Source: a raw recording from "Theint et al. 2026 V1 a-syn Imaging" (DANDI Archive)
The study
Lewy body dementias involve alpha-synuclein aggregates in cortical neurons and impaired visual perception. The authors inject mouse primary visual cortex (V1) with alpha-synuclein pre-formed fibrils, which seed aggregates, or a control solution, then image neuronal activity awake through a cranial window over months.

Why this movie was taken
It is one of many recordings of spontaneous and visually evoked activity, not chosen for its content, and may be uneventful. Thy1-jRGECO1a mouse 641, awake and head-fixed, 4 months after injection; fibrils or control is not stated. Two-photon imaging, upper layers of V1, depth not given. Left: jRGECO1a fluorescence, brighter when neurons and processes fire; it does not report aggregates. Right: same field, dF/F against each pixel's 30th percentile, black 0% to white +82%; faint flickering grain is photon noise. By protocol, gratings in one of 8 directions appear for 1 s, then 3 s of gray; onsets and directions are unknown. 150 frames, 0.4 s apart (4 raw frames averaged, 10 Hz), 0 to 59.6 s, an excerpt. Pixels 1.1 µm. Frames were rigidly aligned; motion in depth remains, bleaching uncorrected.

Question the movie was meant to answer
Which cells or processes in this field change fluorescence during grating presentation, when, and how strongly?

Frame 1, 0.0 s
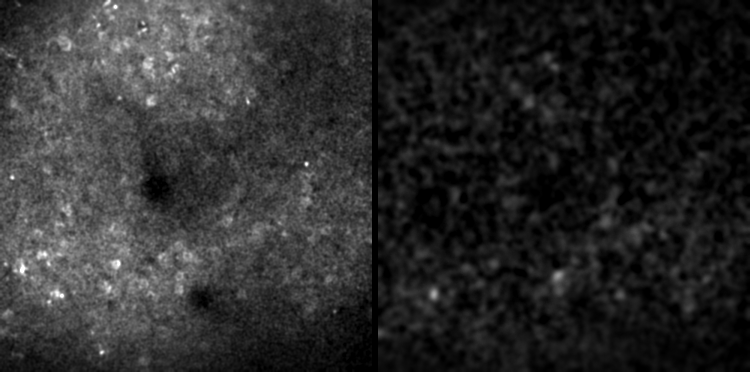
Pyramidal neurons in the upper layers of this awake mouse's V1 are mostly quiet as the excerpt opens, with only a few hints of raised calcium. The Thy1 promoter drives jRGECO1a mainly in excitatory cells. Spikes open voltage-gated calcium channels, and the sensor brightens as calcium binds, then fades as calcium is cleared. It fades quickly: in V1 of four Thy1-jRGECO1a lines the half-decay averaged only 0.11-0.18 s (PMC6181368). Several somata appear as rings because the sensor fills the cytoplasm but is largely excluded from the nucleus; the haze between them is neuropil, the mesh of dendrites and axons. The dark patches are probably blood vessels, which lack sensor and shadow the tissue beneath. The small, steady bright dots could be sensor trapped in lysosomes, known in these mice (PMC6181368), or lipofuscin; they do not mark synuclein aggregates.

In mouse V1, many neurons prefer particular grating directions, so each stimulus should recruit a sparse, scattered subset, and the study asks whether seeded synuclein alters that recruitment. Here dF/F is near baseline almost everywhere. One soma-sized spot among the ringed cells near the lower vessel is modestly raised, perhaps from recent firing. Another coincides with a cluster of bright puncta, where slight tissue movement could mimic activity. One frame cannot tell grating from gray.

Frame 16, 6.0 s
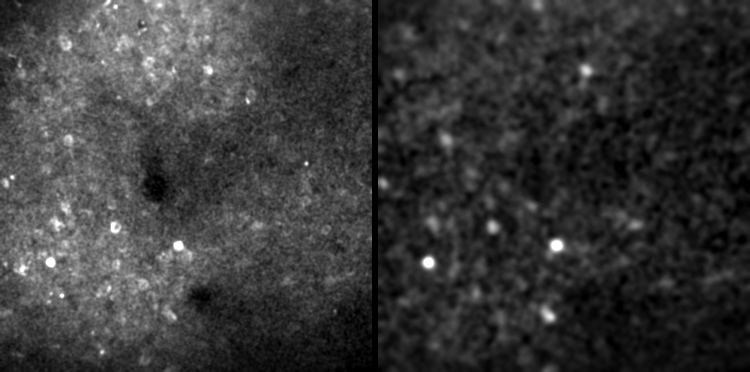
Pyramidal neurons fire in two scattered volleys, probably each driven by a grating, because they start 4 s apart, the length of one trial. At 1.2-2.0 s a ringed neuron between the central vessel and the lower ringed group, a vessel-side ring and two far-side somata brighten together. At 5.2-6.0 s the first of these fires again, now with a vessel-side neuron that climbs over three frames to about 80% dF/F and a lower-group soma near the top of the scale. Their filled, compact somata suggest bursts large enough to hide the nuclear shadow. Only part of the first set recurs, as expected if the two gratings drift in different directions and neighbouring cells prefer different ones.

Not all firing belongs to the volleys. One upper-patch soma leads at 0.8 s, and a diffuse far-side cell saturates at 4.0-4.4 s, when the steady puncta dim by about a tenth, so slight tissue movement may add to it. Between the volleys, at 2.4-2.8 s, fluorescence falls by more than a tenth across the field while the puncta hold steady, which points to neuropil quieting rather than movement in depth.

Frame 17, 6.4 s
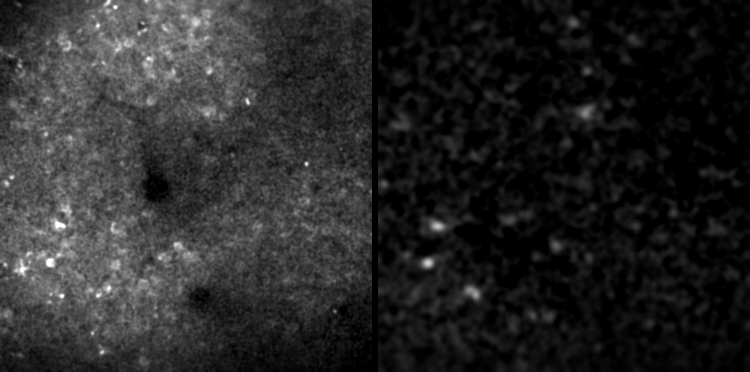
The neurons active at 6.0 s stop firing, and much of their calcium signal clears within one 0.4 s frame. That speed suits the sensor in these mice, whose half-decay is well under 0.2 s (PMC6181368). The strongest neuron, beside the lower vessel, drops from about 80% to 30% dF/F but keeps a faint ring; its lower-group partner, which fired comparably, keeps a clear signal; and the ringed neuron nearer the central vessel returns to its resting outline. The small steady puncta do not change in brightness, so the tissue has probably stayed in plane, and they and other fine structures stand out only because the neuropil between them dims.

Neuropil falls by about a tenth across the field, about 4 s after the dip that followed the first volley. A repeat at the trial period suggests that the network quiets after each grating, perhaps through inhibition or loss of drive. A small lower-group cell and one in the upper patch are brighter now, so some neurons probably fire late. The brightening beside the punctate cluster is weaker evidence of spiking.

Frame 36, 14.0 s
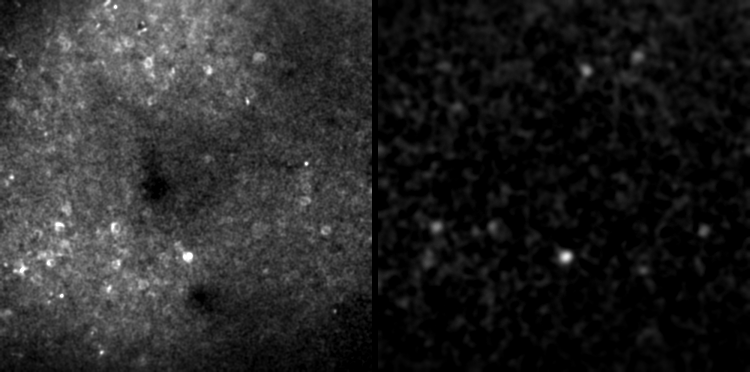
Pyramidal neurons are nearly silent after 6.4 s, give a weak response near 10.0 s, and then fire a clear volley at 13.2-14.0 s that fits a grating. Several of the same cells lead it as at 1.2-2.0 s, three trials earlier: the ringed neuron between the central vessel and lower group, a vessel-side ring that stays above 60% dF/F for three frames, and two far-side somata. An upper-patch soma joins them. Neighbouring vessel-side rings stay dim, in keeping with V1's intermixed preferences. At 9.6-10.0 s a different, weaker set near the lower group rises, also on the 4 s schedule.

Other firing falls outside these times. A neuron at the upper patch's margin is bright at 11.2-11.6, 12.8 and again at 14.0 s, probably from separate bursts. One far-side cell is active at 11.2-11.6 s and fades to near baseline before joining the volley. At 7.6 and 10.4 s fluorescence drops across the field, but the steady puncta keep their brightness and the rings stay sharp, so neuropil itself has gone quiet. At 10.4 s one small, bright lower-group cell is the exception.

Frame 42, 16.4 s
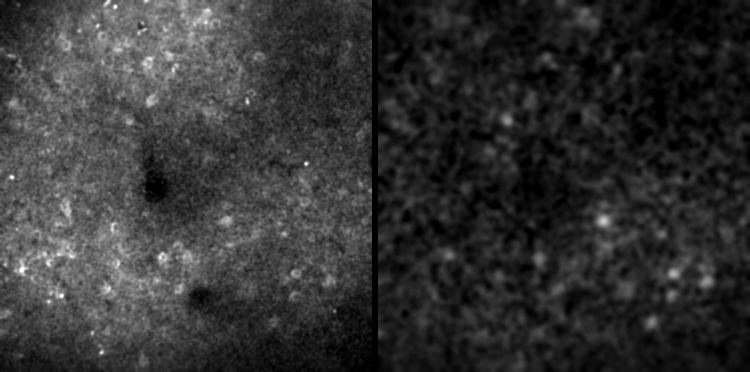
Pyramidal neurons fire in turn between volleys over these 2.4 s, and activity ends in a group on the far side of the lower vessel. The vessel-side cell bright at 14.0 s falls by more than half at 14.4 s, as the field enters its post-volley dip, then partly recovers at 14.8 s, probably through another brief burst. The upper patch's far-margin neuron stays raised until 15.6 s, suggesting repeated spikes. Another upper-patch cell peaks at 15.2 s and fades over two frames, while a second neuron beside the lower vessel builds to a peak at 15.6 s and then declines. These graded time courses fit bursts and calcium clearance.

By 16.4 s several new far-side somata and the surrounding neuropil brighten together. Their rings become visible because their cytoplasm fills with signal; the steady puncta hardly change, so movement in depth is a weaker explanation. This group fires about 3 s after the 13.2 s volley began, earlier than the next one would be due, so ongoing activity during the gray screen fits better than a grating response.

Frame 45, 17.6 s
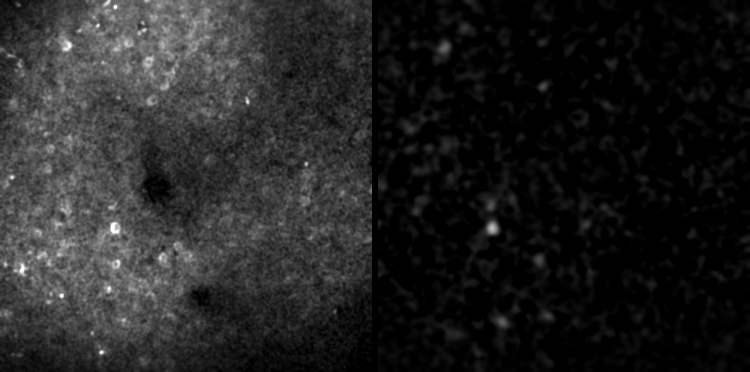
The ringed neuron between the central vessel and the lower group fires a burst at 17.6 s, while the far-side group active at 16.4 s has gone quiet. Those far-side somata lose most of their dF/F by 16.8 s, as the fast sensor allows when firing stops, and the steady puncta do not change, so there is little sign that they moved out of focus.

The ringed neuron is already distinct at 17.2 s with little dF/F, then brightens strongly within one frame as the surrounding neuropil falls. Nearby vessel-side rings, equally in focus, do not follow, so calcium entry during spiking explains the rise. Its nucleus still looks darker than the cytoplasm. The same neuron fired at 1.2-2.0, 5.2-6.0 and 13.2-14.0 s, and 17.6 s falls at the same point of the 4 s cycle, so a grating is the likeliest drive, with one silent trial near 9-10 s. It responds across several successive trials, suggesting broad direction tuning. Few other cells join, so this grating recruits a sparse response here while neuropil declines.

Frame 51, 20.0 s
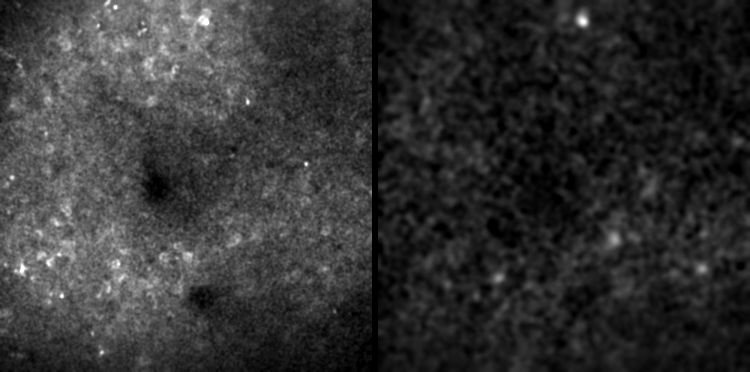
Pyramidal neurons and neuropil fall quiet after 18.0 s, then a broad rise builds from 19.2 s. The ringed burst cell weakens at 18.0 s and returns to baseline by 18.4 s, as expected when spiking ends and calcium clears; a vessel-side neuron, the strongest cell at 6.0 s, is modestly raised at 18.0 s. At 18.4 and 18.8 s fluorescence is more than a tenth below average, yet the steady puncta and the rings near the lower vessel are undimmed, so the neuropil has quieted rather than moved. Similar lows came at 2.4-2.8, 6.8-7.6, 10.4 and 14.4 s, about one trial apart and just after each volley, which ties the neuropil to the stimulus cycle.

One ringed cell by the lower vessel peaks at 19.2 s and fades at 19.6 s. By 20.0 s neuropil is modestly raised across the field, and an upper-patch soma, only faintly raised at 19.6 s, is the strongest, probably bursting. Weaker rises appear in far-side somata. This build-up comes during the expected gray period, so it probably reflects recovery of ongoing activity, with arousal another possible source.

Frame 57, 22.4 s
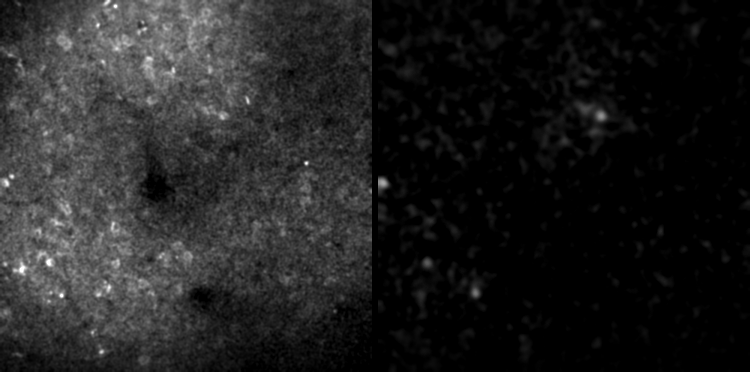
Pyramidal neurons fire in relay through a broad rise in neuropil calcium, and a grating probably drives the later part, at 21.2-22.0 s. The upper-patch soma seen at 20.0 s fades over two frames while a neighbour peaks at 20.8 s. The activity then shifts to the lower ringed group's side, where one soma brightens at 21.2 s, stays strong at 21.6 and 22.0 s and is weaker at 22.4 s, a clear burst followed by calcium clearance.

The ringed neuron nearer the central vessel fires at 21.2 and 22.0 s, its usual place in the 4 s cycle, with a gap between. A sensor this fast can show such a gap as two bursts within one grating. The steady puncta dim by some 15% at 22.0 s alone, so a brief tissue movement may have altered amplitudes in that frame. At 22.4 s the puncta are back to normal as nearly all signal drops out, so the collapse is probably the neuropil quieting that follows each volley rather than a lost plane. The small rise left at the upper patch's margin may be real firing.

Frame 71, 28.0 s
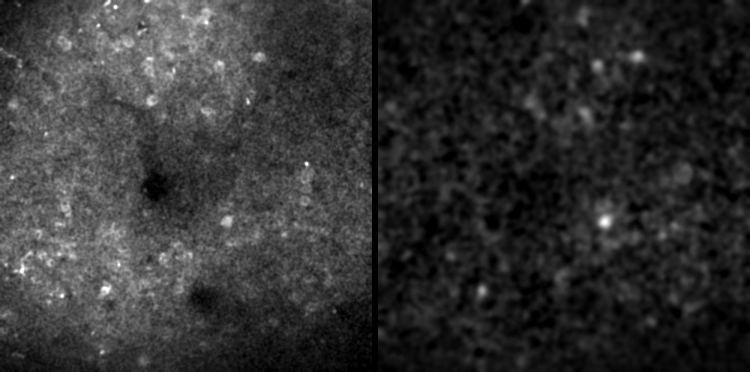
A scattered set of pyramidal neurons fires together at 25.2 s, probably in response to a grating, then falls quiet and is replaced by another set at 28.0 s. The first set includes an upper-patch soma, the ringed neuron between the central vessel and lower group, a far-side cell and vessel-side rings. The same cells led the 13.2 s volley, 12 s or three trials earlier, and several also fired at 1.2-2.0 s, so this looks like a repeated, tuned response. The upper-patch cell fades over two frames, the ringed and far-side cells more gradually, and a vessel-side cell persists to 26.0 s. By 27.2 s almost all signal has cleared.

Neuropil is also low at 24.4-24.8 s, before this volley, so its rhythm is less regular than the somatic one. At 28.0 s it rises again, with a strong soma between the vessels and two upper-patch cells. This second rise begins 2.8 s after the first, too soon for the next grating at equal latency. The steady puncta barely change, so gray-screen firing is likelier than movement.

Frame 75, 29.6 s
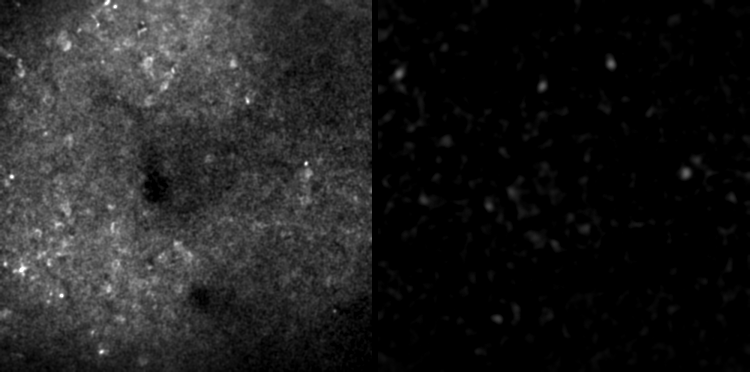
Pyramidal neurons drop out of the 28.0 s rise at different times, and only a few small signals remain in nearly silent neuropil by 29.6 s. The strong soma between the vessels loses most of its dF/F by 28.4 s, within reach of this sensor's fast decay once a burst ends. The upper-patch margin cell stays strong at 28.4 s and is gone at 28.8 s. Two other upper-patch cells brighten then, each for about one frame.

At 29.2 s, when the next grating response is due on the 4 s cycle, a cell near the central vessel and one on its far side rise briefly, and an upper-patch cell persists to 29.6 s. The response is weak: the ringed neuron that fired at 25.2 s stays silent, as it did near 9-10 s, so this direction may suit few of the cells in the field. A small far-side spot and a second upper-patch spot also appear at 29.6 s. The steady puncta hold their brightness, giving little sign that the plane shifted; vessel-side rings look softer as their calcium signal and the neuropil decline.

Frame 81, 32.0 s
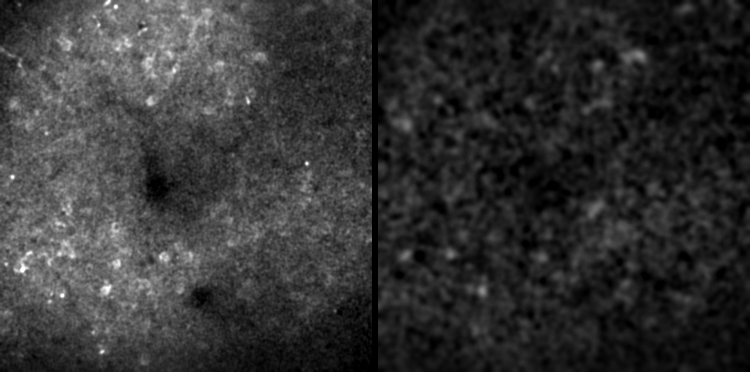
Neuropil calcium probably rises across much of V1 here, a shared increase in dendritic and axonal activity with only modest somatic firing. The far-side spot left from 29.6 s fades by 30.4 s. One upper-patch soma, with a faint halo, brightens at 30.4 s and fades by 30.8 s, plausibly a brief burst.

The field is then almost silent until neuropil rises within one frame at 31.2 s and stays raised to 32.0 s. The vessel-side rings stay sharp throughout and the steady puncta hold their brightness, so a change in plane or laser power is unlikely to account for it. Somata take turns: upper-patch neighbours at 31.2 s, an edge cell at 31.6 s, then upper-patch margin and lower-group cells at 32.0 s, all weak.

The 30.8 s low follows a grating's expected response time, like most of the earlier ones, and the recovery comes during the gray screen. Neuropil therefore follows the roughly 4 s cycle but does not simply brighten with the grating; it tends to quieten after the somatic response and rebuild before the next.

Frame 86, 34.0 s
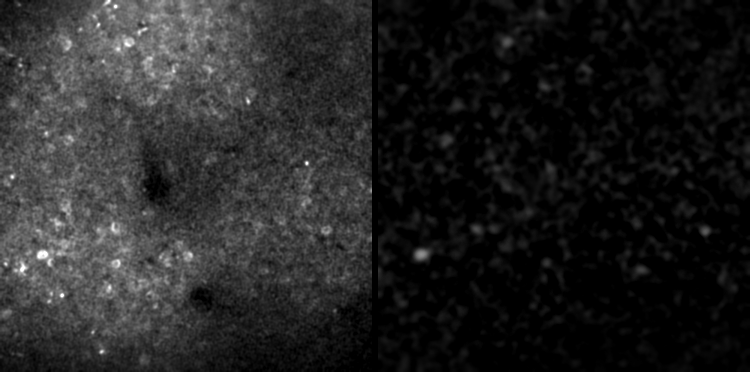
A few pyramidal neurons fire together at 33.2 s, very probably in response to a grating. A far-side soma becomes a bright ring beyond the top of the dF/F scale, fades through 33.6 s and is weak at 34.0 s; its outline remains as the signal falls, as expected for a burst followed by calcium clearance. The same cell fired at 1.2-2.0, 13.2 and 25.2 s. From 1.2 to 33.2 s is 32 s, exactly eight trials, so the eight directions may be shown in a fixed order and this grating may repeat the first.

Two upper-patch neighbours mostly fade within a frame, while a lower-group cell builds to 33.6 s and stays strong at 34.0 s, suggesting more sustained spiking. The neuropil rise of 31.2-32.0 s weakens at 32.4 s, recovers until 33.2 s and then falls as the somata respond, the order seen in earlier cycles. One vessel-side soma is briefly raised at 32.4 s. The steady puncta stay nearly constant, so these changes need no shift in plane.

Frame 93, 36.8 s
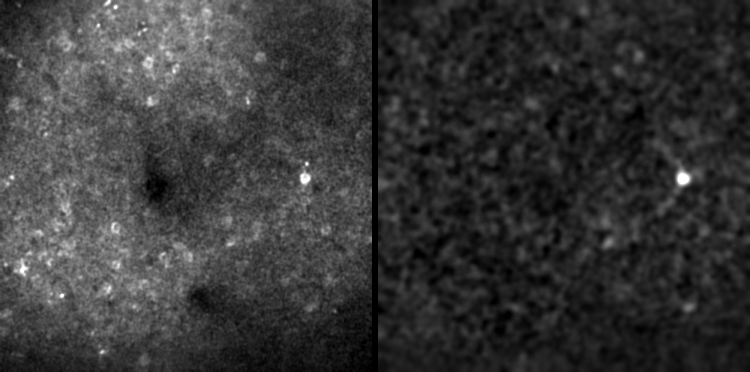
One far-side pyramidal neuron fires a strong burst at 36.8 s, among the most convincing in the movie so far. Its soma fills in and goes beyond the top of the dF/F scale, and two thin processes leading from it brighten too. They are probably dendrites, with calcium entering as spikes propagate back from the soma. The same cell was already a visible ring at 35.2 s with only weak dF/F, and a steady punctum beside it barely changes, so focus does not explain the rise.

Before this, the lower-group cell active at 34.0 s drops to a weak residue within one frame, as the fast sensor allows when firing stops. A neighbour brightens briefly, and the field is nearly silent by 35.2-35.6 s, about one trial after the previous low. Between the vessel and the far side, a soma becomes bright at 36.4 s and largely fades by 36.8 s, fitting a brief burst. Neuropil recovers strongly by 36.8 s, a little before the next grating response is due, so the far-side burst probably belongs to gray-screen activity, although an early response cannot be excluded.

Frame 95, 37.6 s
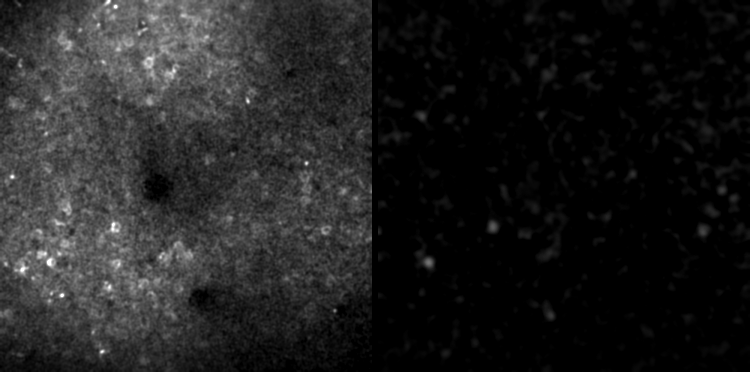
The ringed neuron between the central vessel and the lower ringed group fires again at 37.2 s, while the far-side cell's calcium clears. The ringed neuron was in focus at 36.8 s with little dF/F; its cytoplasm then brightens to about 60% within one frame and keeps a weaker signal and a clear ring at 37.6 s. It is the cell that fired at 17.6, 21.2 and 25.2 s, and 37.2 s falls at the same point in the 4 s cycle, so a grating is the likely cause.

The far-side soma falls from above the scale to about a quarter of its peak by 37.2 s and to near baseline at 37.6 s. A half-decay below 0.2 s permits this, its ring is still visible at 37.2 s and a steady punctum next to it does not dim, so it stayed in plane and its burst stands.

A lower-group cell brightens from 37.2 to 37.6 s. Neuropil meanwhile falls to near baseline. The grating thus seems to recruit a few somata here while the wider network declines.

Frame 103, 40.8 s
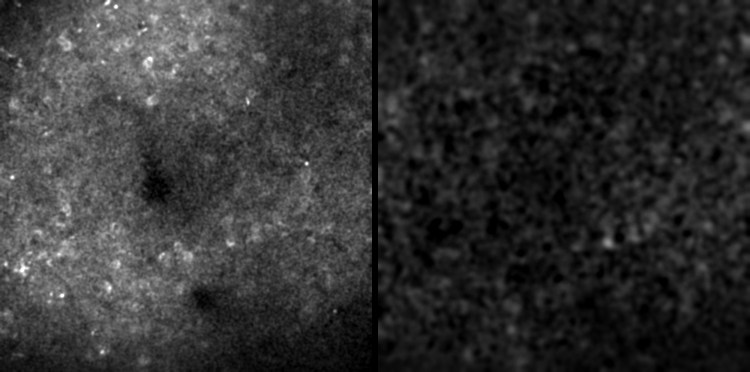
Neuropil calcium probably rises gradually across this part of V1, spreading from the far side to most of the field while few somata fire strongly. First, the ringed neuron from 37.2 s holds a moderate signal at 38.0 s and loses it by 38.8 s, which supports firing through the grating followed by calcium clearance. A vessel-side soma joins it at 38.0 s, having been the strongest cell at 6.0 s, 32 s or eight trials earlier, and a cell beside the lower vessel is raised too. Only a small neighbour is raised at 38.8 s.

The diffuse rise starts on the far side at 39.2 s, gains two somata there at 39.6 s, and covers nearly everything by 40.8 s. An upper-patch margin cell is raised at 40.4 s. A small far-side structure beyond the vessel-side rings is visible from 39.6 s and peaks at 40.8 s. The steady puncta keep their brightness throughout, so movement in depth is unlikely to be the cause. The build-up fills the expected gray period, which fits recovering ongoing activity or arousal better than a grating onset.

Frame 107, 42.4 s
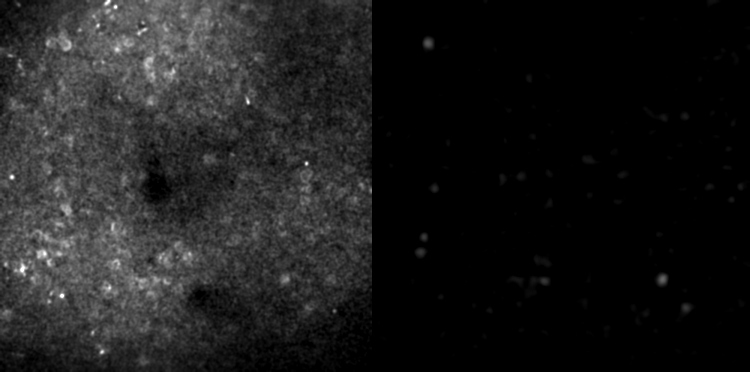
Neuropil activity subsides here while a scattered set of neurons gives a weak response at 41.2-42.0 s, the time a grating response is due, before almost all signal drops out at 42.4 s. Two far-side somata stay modestly raised, fitting low-rate spiking. At 42.0 s a soma beside the central vessel, building from a faint signal, and two cells near the lower group are clearest. The two lower-group-side cells also led the weak response at 10.0 s, 32 s or eight trials earlier, which suggests that they prefer this grating's direction and that directions recur in a fixed order.

The final collapse is fast and widespread, but sensor decay allows it and the steady puncta hold their brightness as the vessel-side rings stay sharp. It therefore looks like the neuropil quieting that follows most responses. A compact far-side soma and an upper-patch margin cell stand out only then, probably through brief firing. The far-side structure bright at 40.8 s is gone by 41.2 s, again within the sensor's range.

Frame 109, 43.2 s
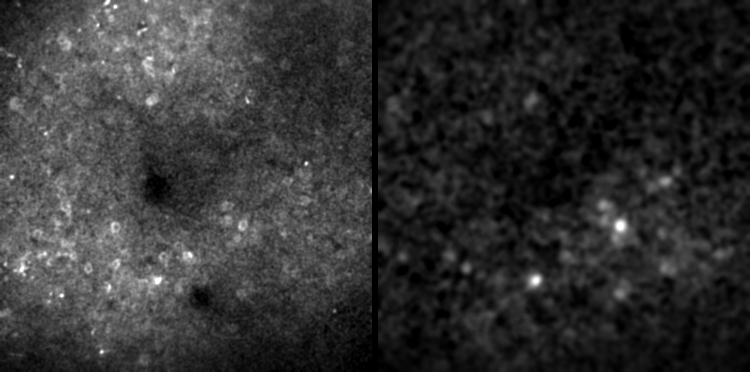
Pyramidal neurons and neuropil stay almost silent at 42.8 s, then a broad rise appears within one frame at 43.2 s, led by two strongly active somata. One is beside the lower vessel, where its position was already marked by a bright patch with only a faint dF/F signal; it now fills in near the top of the scale. The other, between the central vessel and the far side, had no clear outline at 42.8 s and is now a bright ring amid weaker neighbours. A quiet jRGECO1a cell can be nearly invisible against neuropil, and the steady puncta hold the same brightness in both frames, so bursts are likelier than passage into focus.

The compact far-side and upper-patch margin cells seen at 42.4 s lose their signals by 42.8 s, so their firing was brief. The rise comes about 2 s after the response window that began at 41.2 s and before the next is due, so it probably belongs to gray-screen activity: local ongoing firing or a moment of arousal rather than a grating response.

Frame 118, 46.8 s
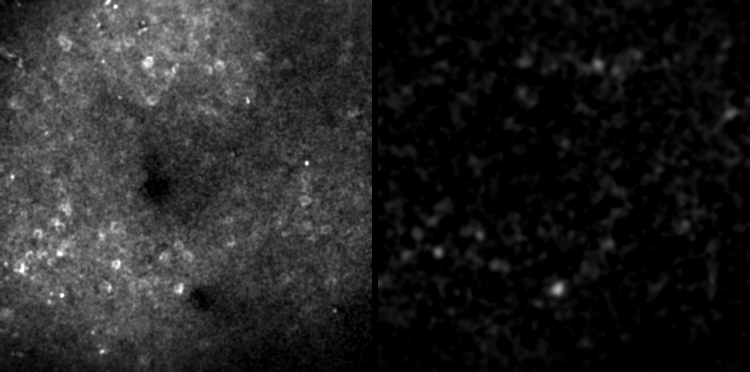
Pyramidal neurons fall quiet after 43.2 s, and a different scattered set fires at 45.2-46.0 s, very probably in response to a grating. Both strong somata from 43.2 s lose their signal by 44.0 s, as brief bursts would. A weak, diffuse neuropil rise at 44.8 s precedes the new group: a far-side soma beyond the top of the dF/F scale, one in the upper patch, a vessel-side pair, and the ringed neuron near the lower group with its neighbour.

This group closely repeats the 13.2 s volley, 32 s or eight trials earlier, and the far-side soma is the one that also fired at 1.2-2.0, 25.2 and 33.2 s. A recurring set at a recurring time is strong evidence for direction-tuned visual responses with directions shown in a fixed order. The far-side soma stays above 60% through 46.0 s and drops near baseline by 46.4 s, when most signals are gone and the grating has probably ended.

At 46.8 s a ringed soma beside the lower vessel brightens, a different cell from the one at 43.2 s. It and the 43.2 s pair fire between response times, so they are more likely spontaneous.

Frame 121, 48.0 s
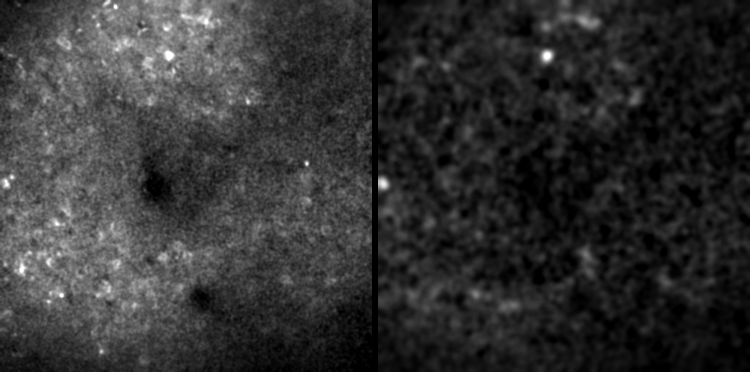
Single neurons fire one after another, then neuropil calcium builds across V1, all before the next grating response is due. The neuron beside the lower vessel fades at 47.2 s but keeps its outline, as spiking followed by calcium clearance would look. In that frame a soma between the vessels jumps past the top of the dF/F scale while rings elsewhere stay much the same, favouring a burst. It falls to about a quarter of that by 47.6 s, fast but possible with this sensor, and the steady puncta hold, so loss of focus is not needed to explain it.

Diffuse signal rises from 47.6 to 48.0 s, fitting recovery of ongoing activity in the gray period or arousal. An upper-patch soma peaks at 47.6 s; at 48.0 s a compact neighbour and a cell at the field's edge are strongly raised. At 48.0 s the puncta dim slightly, and lower-group rings soften, so a small tissue movement may now be starting, as happens when awake mice run or shift posture. It could modify these last amplitudes but is unlikely to have created them.

